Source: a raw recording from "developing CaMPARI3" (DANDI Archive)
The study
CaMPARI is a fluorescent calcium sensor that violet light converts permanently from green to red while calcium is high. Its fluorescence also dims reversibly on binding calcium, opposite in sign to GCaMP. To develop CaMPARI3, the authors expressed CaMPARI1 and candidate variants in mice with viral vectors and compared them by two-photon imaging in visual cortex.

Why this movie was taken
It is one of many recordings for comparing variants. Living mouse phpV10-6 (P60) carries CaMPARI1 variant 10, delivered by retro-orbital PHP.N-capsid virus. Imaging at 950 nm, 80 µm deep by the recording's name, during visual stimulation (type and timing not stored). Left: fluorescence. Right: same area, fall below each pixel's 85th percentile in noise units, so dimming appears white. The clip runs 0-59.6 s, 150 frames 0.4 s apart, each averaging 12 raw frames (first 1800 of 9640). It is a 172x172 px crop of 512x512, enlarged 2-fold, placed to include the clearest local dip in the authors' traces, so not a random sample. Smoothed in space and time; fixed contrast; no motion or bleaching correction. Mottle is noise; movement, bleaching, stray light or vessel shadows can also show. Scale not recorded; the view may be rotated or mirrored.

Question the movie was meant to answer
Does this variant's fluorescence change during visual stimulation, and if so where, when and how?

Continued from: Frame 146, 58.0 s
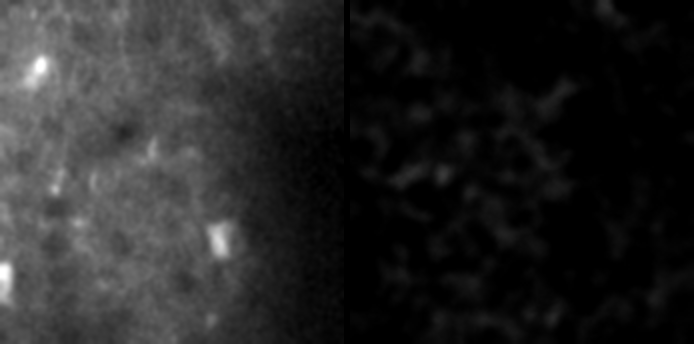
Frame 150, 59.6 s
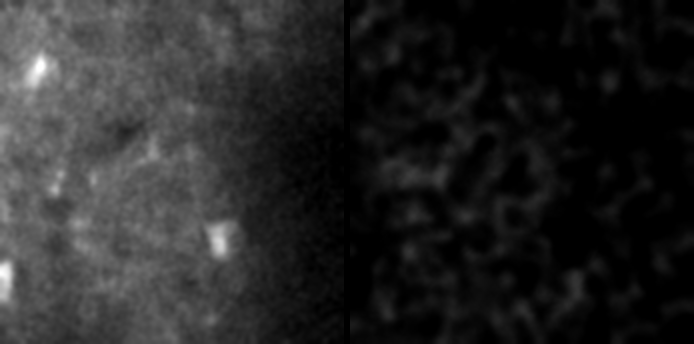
The clip ends as another weak, shared dimming begins, in the flank cell as well as the neuropil. The tissue stays bright until 58.8 s; by 59.6 s the flank cell has lost about 3%, the body at the opposite edge about 2% and the neuropil about 1%, and faint patches build on the map. Synchronous input could load many neurites slightly, but the dark gap stretches into a slanted streak and empty areas open among the patches, so slight movement is at least as likely. Smoothing also has fewer neighbouring frames to average at the clip's end, which may raise the noise.

The two small processes remain dimmed together until the patches merge around them, so their independence, suggested at 58.0 s, is less secure.

The flank cell is still bright, with only small dips since about 44 s. Overall, this variant probably reported three reversible calcium loads in that one cell or thick dendrite, differing in size and duration. The two large ones began together with dimming in the opposite-edge body and the neuropil. The neuropil responses remain unproven, and without stimulus timing none of the events can be called visual.

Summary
CaMPARI variant 10 fills cells and fine neuropil in mouse visual cortex. When firing admits calcium, calcium-bound calmodulin in the sensor dims the chromophore. As pumps and exchangers clear calcium, brightness should return.

One bright cell or thick dendrite beside the shadowed flank dominated the movie. It began dimming after 4.4 s, lost more than a quarter of its fluorescence by 6.0 s, held that to 7.6 s, regained about half by 10 s and kept a tail until about 17 s. A smaller event of about 7% troughed at 22.8-23.2 s and had cleared by 25.6 s. A third began at 29.6-30.0 s, deepened to about a quarter by 34.8 s, was two thirds cleared by 41.2 s and nearly gone by 45.2 s. These were probably three reversible calcium loads, the third fitting prolonged or repeated firing. Afterwards the cell showed only dips of 3-7%.

The body at the opposite edge dimmed by about 15% in the first event and a tenth in the third. The whole tissue also dimmed by about 1-4% near 5, 17.5, 22, 30, 47, 49.5 and 59.6 s, and the flank cell dimmed each time. Shared focus or light loss is a strong rival for these weak changes. The neuropil also lost about 10% overall, mostly early and probably partly by bleaching.

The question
The movie answers partly. Fluorescence does change: the flank cell dims repeatedly and recovers, as this sensor should when calcium rises and falls. At 0.0 s it is bright, at 22.8 s it forms a compact spot on the dimming map, at 35.6 s it is strongly dimmed and visibly fainter, and at 46.4 and 58.0 s it is bright again with no spot. Bleaching does not explain such recovery. The tissue shifts little sideways at the onsets, though uncorrected focus shifts may add to them. The body at the opposite edge probably responds too; neuropil responses are weak and unproven. Without stimulus timing, nothing shows that vision drove these events, and a crop chosen for its clearest dip cannot show how common they are.

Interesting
1. The first and third events left long tails, while the smaller second cleared in about three seconds. Larger loads or continued firing may slow recovery. Purified CaMPARI1 itself releases calcium over about 3 s (PMC6202339), so this related sensor may set part of the pace. Confidence: moderate that the durations differ, low on the cause. Test: simultaneous patch recording with controlled spike trains.

2. The flank cell's brightness followed the neuropil's small dips, especially after 43 s, yet only some dips came with a large load. This could be synchronous input, with the cell sometimes firing strongly, or shared focus, light or vessel changes. Confidence: high that they vary together, low that the neuropil part is calcium. Test: co-express a calcium-insensitive marker, correct motion, and record pupil, running and vessel diameter.

3. The tissue first fell at about 4-5 s, and a variant 9 recording that also starts at its first frame falls near 4 s, then dips about every 8 s for several cycles. In related published work, gratings lasted 4 s with 4 or 8 s of gray between them (PMC9871923), so a stimulus cycle is conceivable. After 10 s, however, no fixed period or agreement with that recording was evident here. Confidence: low. Test: align full motion-corrected traces from several mice to logged stimulus times.

